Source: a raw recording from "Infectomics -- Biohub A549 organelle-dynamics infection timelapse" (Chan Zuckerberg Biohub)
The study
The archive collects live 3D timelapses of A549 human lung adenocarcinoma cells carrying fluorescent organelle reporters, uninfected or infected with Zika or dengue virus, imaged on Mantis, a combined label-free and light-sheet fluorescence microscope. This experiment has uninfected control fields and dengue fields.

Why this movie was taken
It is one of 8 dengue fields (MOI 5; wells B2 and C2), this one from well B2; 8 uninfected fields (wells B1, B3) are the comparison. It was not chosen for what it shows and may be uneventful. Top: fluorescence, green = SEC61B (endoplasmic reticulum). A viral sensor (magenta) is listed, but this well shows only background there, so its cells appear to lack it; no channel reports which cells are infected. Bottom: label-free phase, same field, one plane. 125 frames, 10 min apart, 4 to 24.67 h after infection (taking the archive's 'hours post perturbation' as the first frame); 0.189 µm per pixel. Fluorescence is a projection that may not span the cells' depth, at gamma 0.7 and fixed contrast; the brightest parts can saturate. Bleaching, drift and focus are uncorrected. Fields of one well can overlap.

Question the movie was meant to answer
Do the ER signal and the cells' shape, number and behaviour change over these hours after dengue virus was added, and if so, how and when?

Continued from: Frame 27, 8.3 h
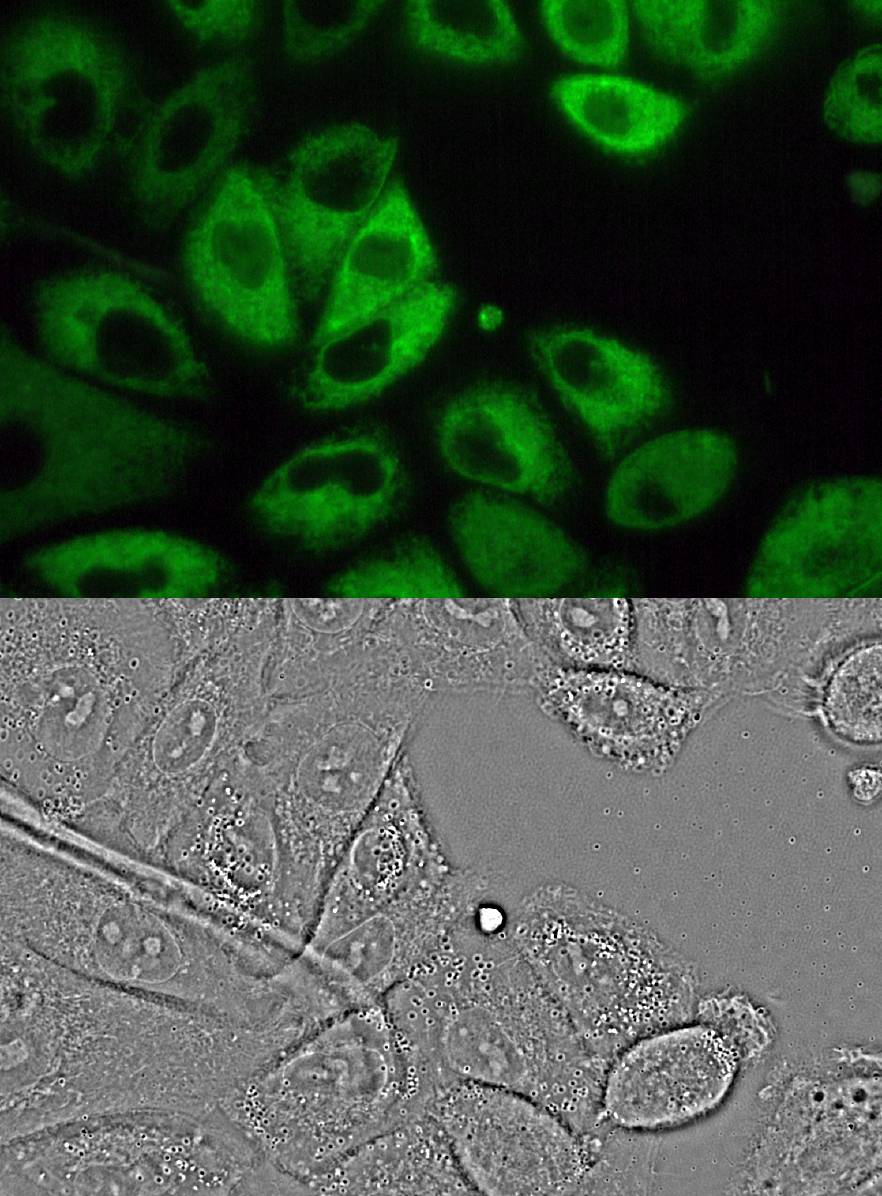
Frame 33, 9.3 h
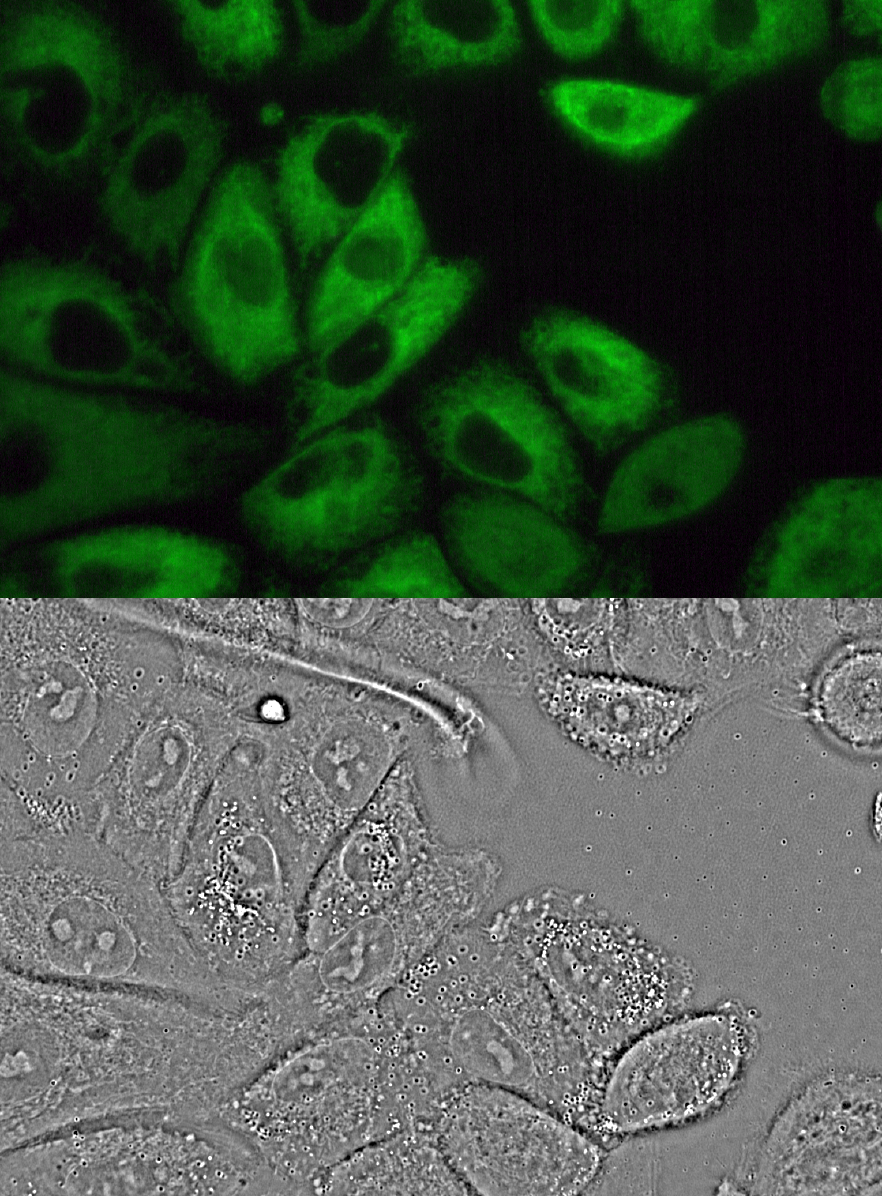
The attached cells are polarizing and crawling, and the ER now follows shape changes that last. From 8.5 h the cell beneath the triangular cell keeps a lobe over the open substrate, and its SEC61B stretches both toward that lobe and into a tapering tail. Unlike its earlier brief ruffles, this protrusion has probably gained adhesions, letting microtubules and ER enter. The left-hand cell's nucleus shifts about 7 µm away from the central cluster while lacy ER strands trail on the near side, as expected if tubules stay anchored there.

The oval neighbour absorbs most of its flap by 8.8 h and becomes spindle-shaped, again suggesting crawling rather than rounding up. SEC61B veils the lower central cell's nuclear void by 9.2 h while neighbouring voids stay clear, probably as the nucleus tilts or ER overlies it.

The upper-right cell has stayed rounded for about 1.5 h without dividing. Delayed mitosis or stress remains possible. Loose fragments and a fibre drift past; no dengue-specific ER change is evident.

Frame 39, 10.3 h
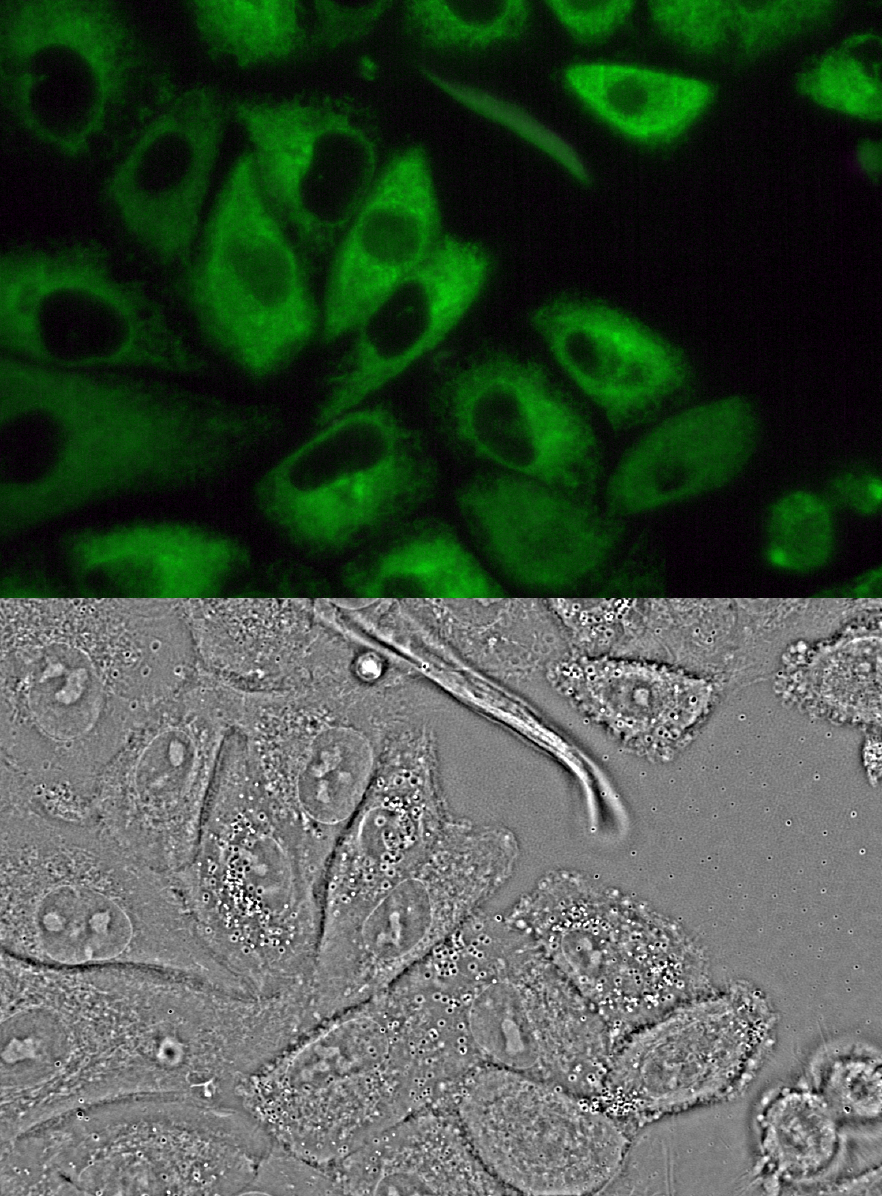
The lower-right cell rounds up and then probably divides, while the attached sheet keeps an ordinary ER. It loses its broad attachment between 9.8 and 10.0 h, becomes a smooth-rimmed sphere, and by 10.3 h two smaller, blebbed bodies lie side by side. Bright SEC61B patches sit at its margins at 10.2 h and on the outer sides of the pair, as ER pushed toward the poles or into polar blebs would. No chromosomes or furrow are resolved, so apoptotic fragmentation remains possible; respreading would settle it.

The upper-right cell probably divides as well, after about 1.7 h rounded. At 9.7 h it is a much smaller, blebbing body, and a second SEC61B-bright, blebbed body lies against its outer side, just inside the field's edge. It then flattens within ten minutes and shows a clear nuclear void by 10.2 h. This argues against death; the second body is probably its sister, although most of it stays out of view.

The uppermost central-cluster cell withdraws ER from its free corner and piles it on the opposite side, probably repolarizing. The lower central cell's nuclear veil clears by 9.5 h, favouring imaged depth. No dengue-specific change is evident.

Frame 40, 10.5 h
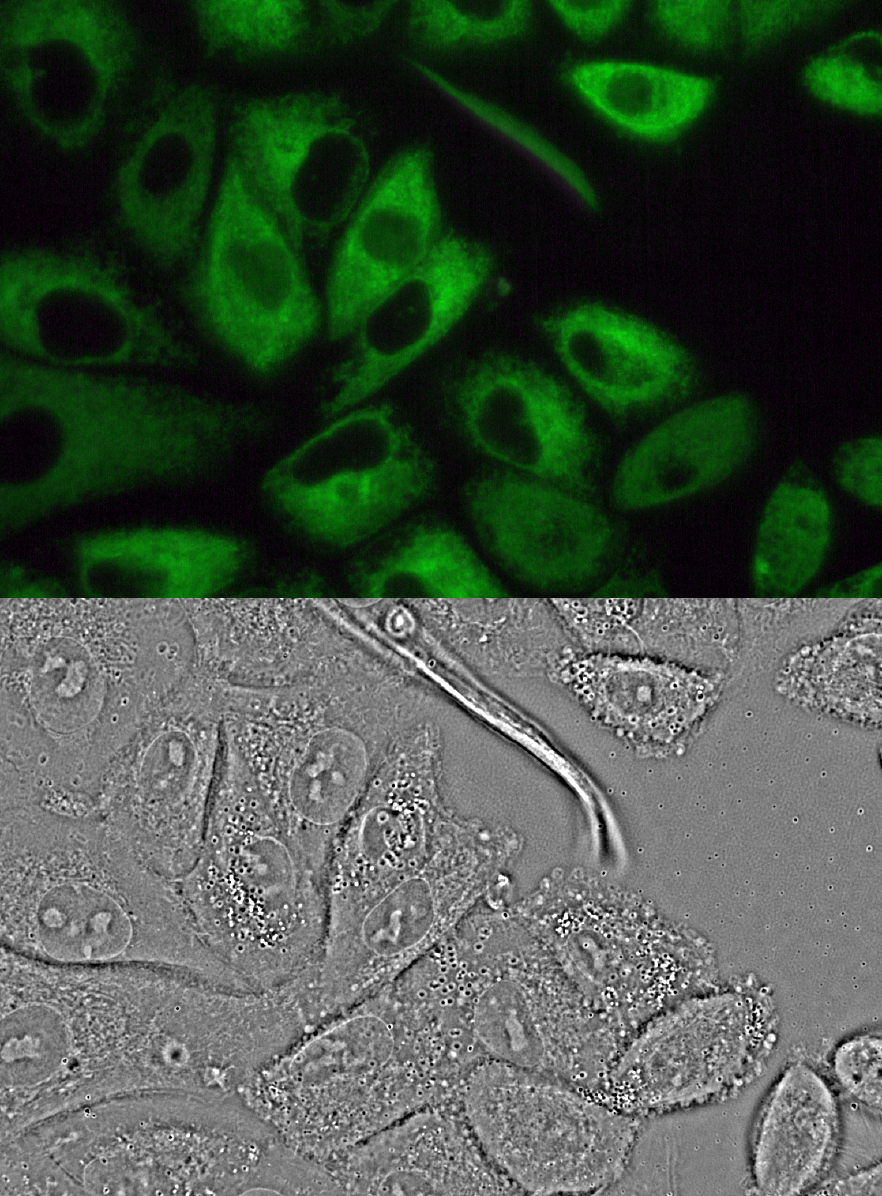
The lower-right pair is respreading, which makes division the much better reading of the previous note and apoptotic fragmentation unlikely. Within about ten minutes the fuller-view daughter goes from a blebbed sphere to a smooth, attached oval roughly twice as long, with a pointed end toward open substrate. Its sister also loses its blebs but stays rounder. This probably reflects cortical actomyosin relaxing after mitosis as adhesions re-form.

The daughter's SEC61B now fills most of the cell and its bright polar patch has shrunk to a small spot, as expected if mitotic ER is redistributing through the cytoplasm. The pointed end is only faintly labelled, so thin cytoplasm may be leading the ER. No clear nuclear void is visible yet, perhaps because ER overlies a small, newly re-formed nucleus.

The cell beneath the triangular cell roughens its leading lobe, while its SEC61B still reaches that side. Elsewhere the ER remains ordinary, with no dengue-specific change.

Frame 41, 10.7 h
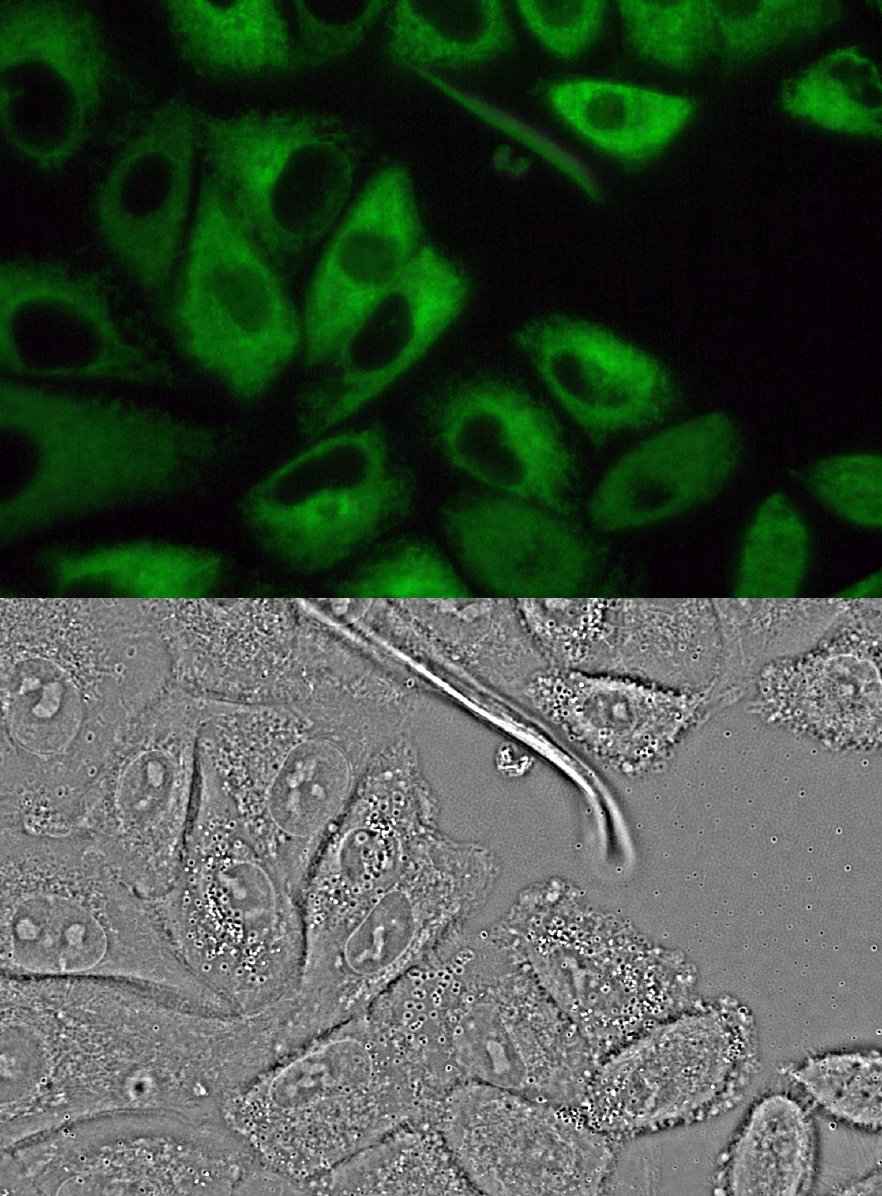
The second daughter at the lower right is now respreading too, which strengthens the division reading. In about ten minutes it goes from a rounded body to a flatter cell with a point reaching roughly 5 µm further over open substrate, beyond what the stage shift explains. SEC61B fills most of it but thins toward the tip, so the new protrusion is probably actin-driven, with ER following. Its sister stays elongated and attached. Neither shows a clear nuclear void yet, leaving nuclear reformation unresolved.

The cell beneath the triangular cell smooths its leading margin, with SEC61B still filling the lobe. A small body beside that margin is gone, and a similar, weakly fluorescent one lies about 25 µm away beside the fibre. It is probably a loose fragment that had added to the roughness noted earlier.

Elsewhere nuclei and ER piles persist; the slightly softer tubules fit a focus shift. No dengue-specific change is evident.

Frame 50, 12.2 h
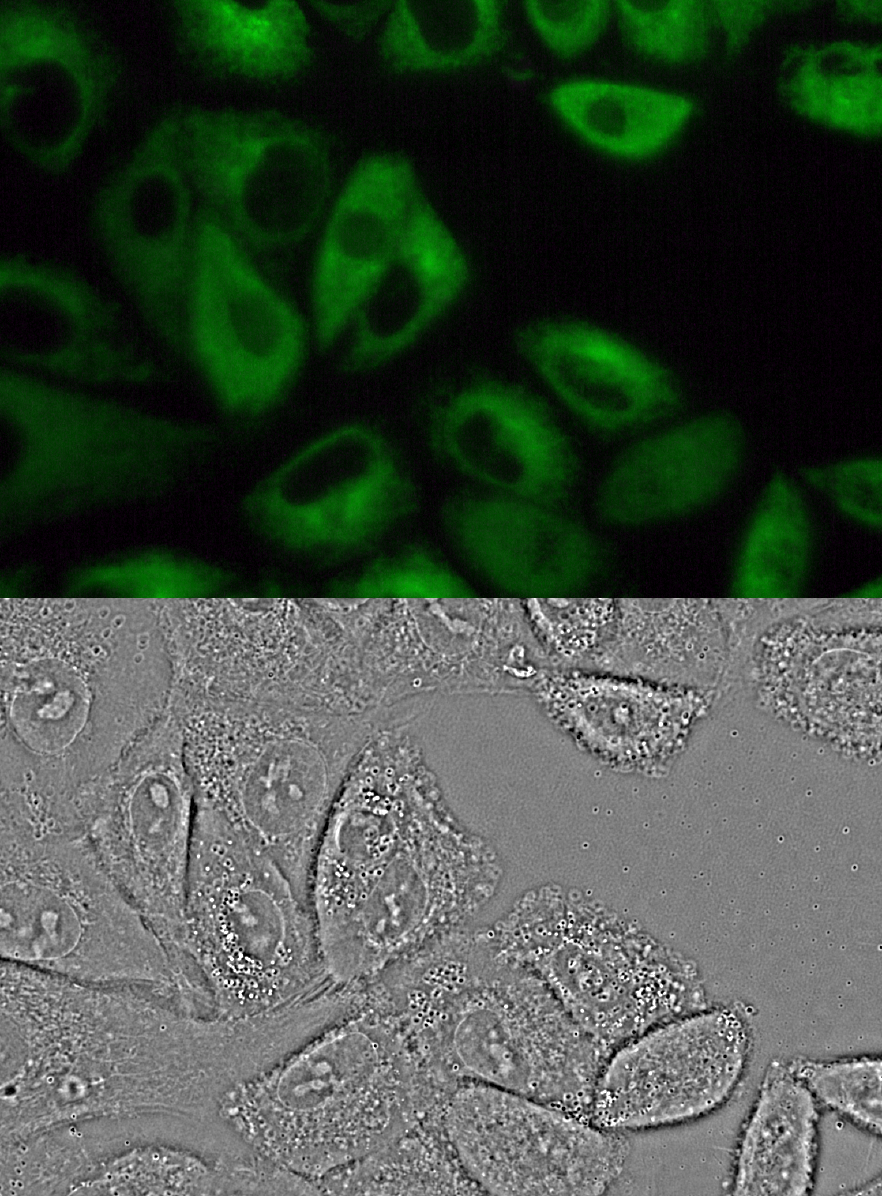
The cell beneath the triangular cell completes a crawling step by releasing its rear. Its SEC61B-labelled tail still reaches toward the lower cells at 11.7 h, pulls back by 12.0 h and ends near the nucleus by 12.2 h, roughly 10 µm shorter. Fine strands appear in the space it left, probably retraction fibres drawn out as rear adhesions give way to actomyosin contraction. ER therefore withdraws with the tail, while its leading lobe stays filled.

Both daughters at the lower right lengthen into tapered, attached cells, one now narrowly pointed. This further supports division, though their nuclei remain unresolved in SEC61B.

The granule-rich cell's oval neighbour draws in its ruffled margin and becomes smooth-rimmed. Its nuclear void fades by 11.7–12.0 h, while other voids stay sharp. Mitotic entry is possible, but overlying ER or simple contraction could look the same.

The softer network at 12.2 h is probably defocus; no dengue-specific change is evident.

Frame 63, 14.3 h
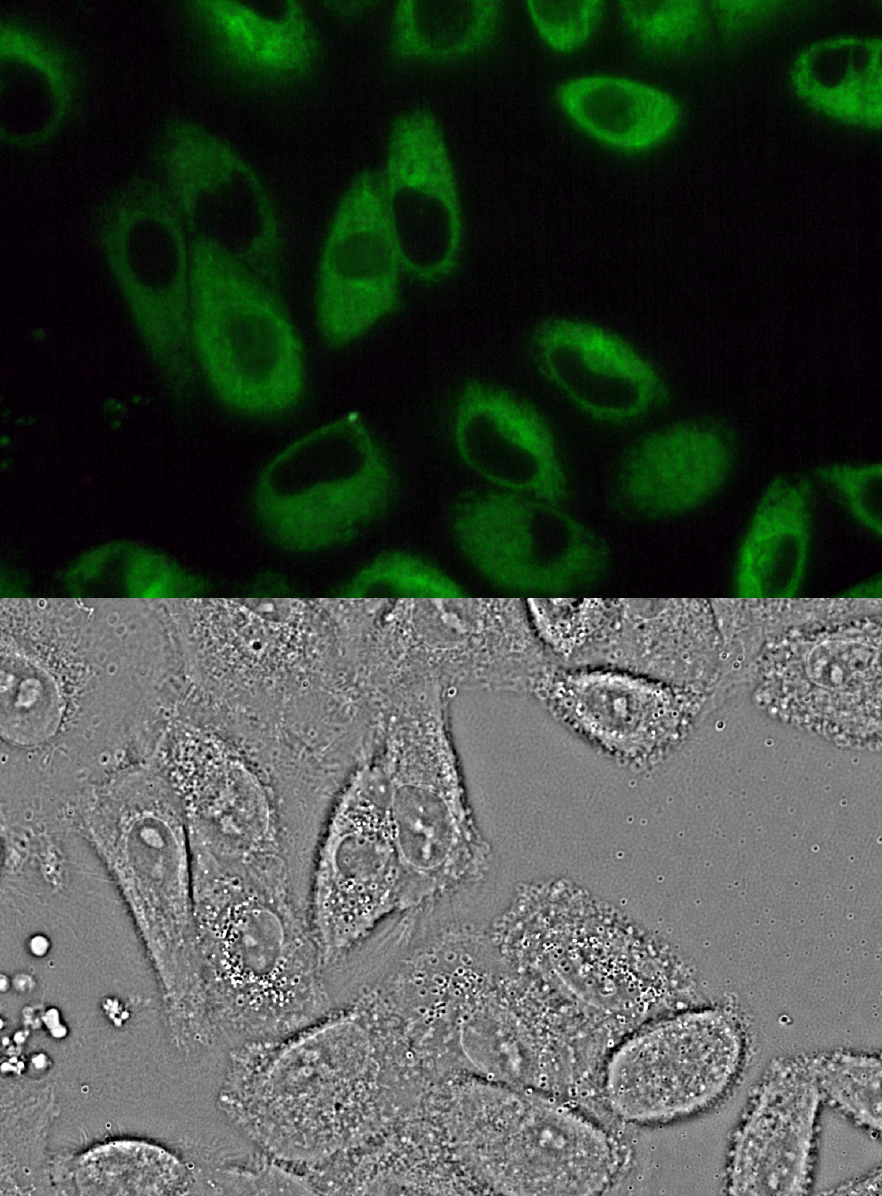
The sheet opens on its left, probably because a cell dies there. The large lower-left cell still spreads more than 30 µm into the field, with a tapered ER arm toward the centre, at 13.5 h; ten minutes later it has left the field entirely. A cluster of pale spheres with faint SEC61B signal then appears at the edge it recoiled toward, at 14.0 h. Contraction this fast, followed by blebs, fits apoptosis, although the cell body is out of view, so simple detachment with unrelated debris is possible. Dengue could be the cause, but nothing here reports infection.

The left-hand cell withdraws more gradually and is gone by 14.2 h, leaving fine strands, probably retraction fibres.

The cell beneath the triangular cell turns, giving up its lobe for a long extension toward the upper cells, which ER fills. The uppermost central-cluster cell narrows, and its SEC61B nuclear outline becomes notched, probably by deformation.

A lower-right daughter now shows a clear nuclear void, further supporting completed division. The oval neighbour still lacks one but has not rounded or divided, weakening mitotic entry. The spot on the cell bordering the gap also appears in the sensor channel, favouring autofluorescence. No dengue-specific ER change is evident.

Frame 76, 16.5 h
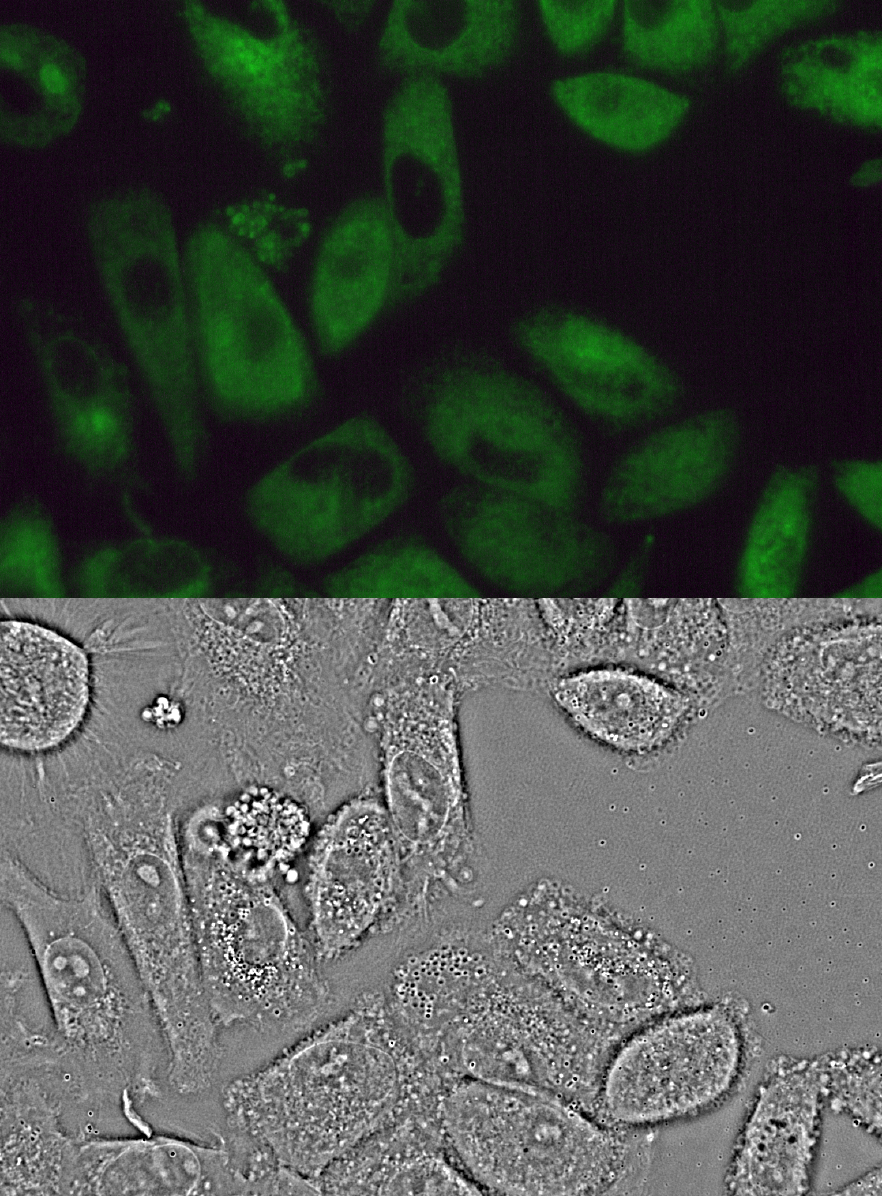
The uppermost central-cluster cell dies, the first death here seen in full view. It is still spread, with ordinary SEC61B around its nuclear void, at 15.5 h; ten minutes later it has shrunk and pushes out balloon-like blebs, and by 16.2–16.5 h it is a cluster of small bodies retaining SEC61B. This speed fits apoptosis, with actomyosin contraction packaging ER into blebs. Its earlier narrowing may have been a prelude, but its ER gave no obvious warning. Dengue could be the cause, but so could sporadic death, and infection is not reported.

A cell crawls in from the left at 14.7 h and spreads into the opened gap, its ER gathered into a bright patch beside the nucleus. It may be the left-hand cell returning or a neighbour. Dengue can concentrate ER there, but this pile was present on arrival and may reflect polarity. The upper-left cell rounds up abruptly between 16.2 and 16.3 h, leaving retraction fibres. A bright SEC61B patch sits beside a dark centre, much as in the lower-right cell when it divided, so mitosis is likely, though detachment is possible.

The oval neighbour remains attached and undivided. SEC61B dims and softens across most cells together, probably from bleaching or defocus rather than ER loss.

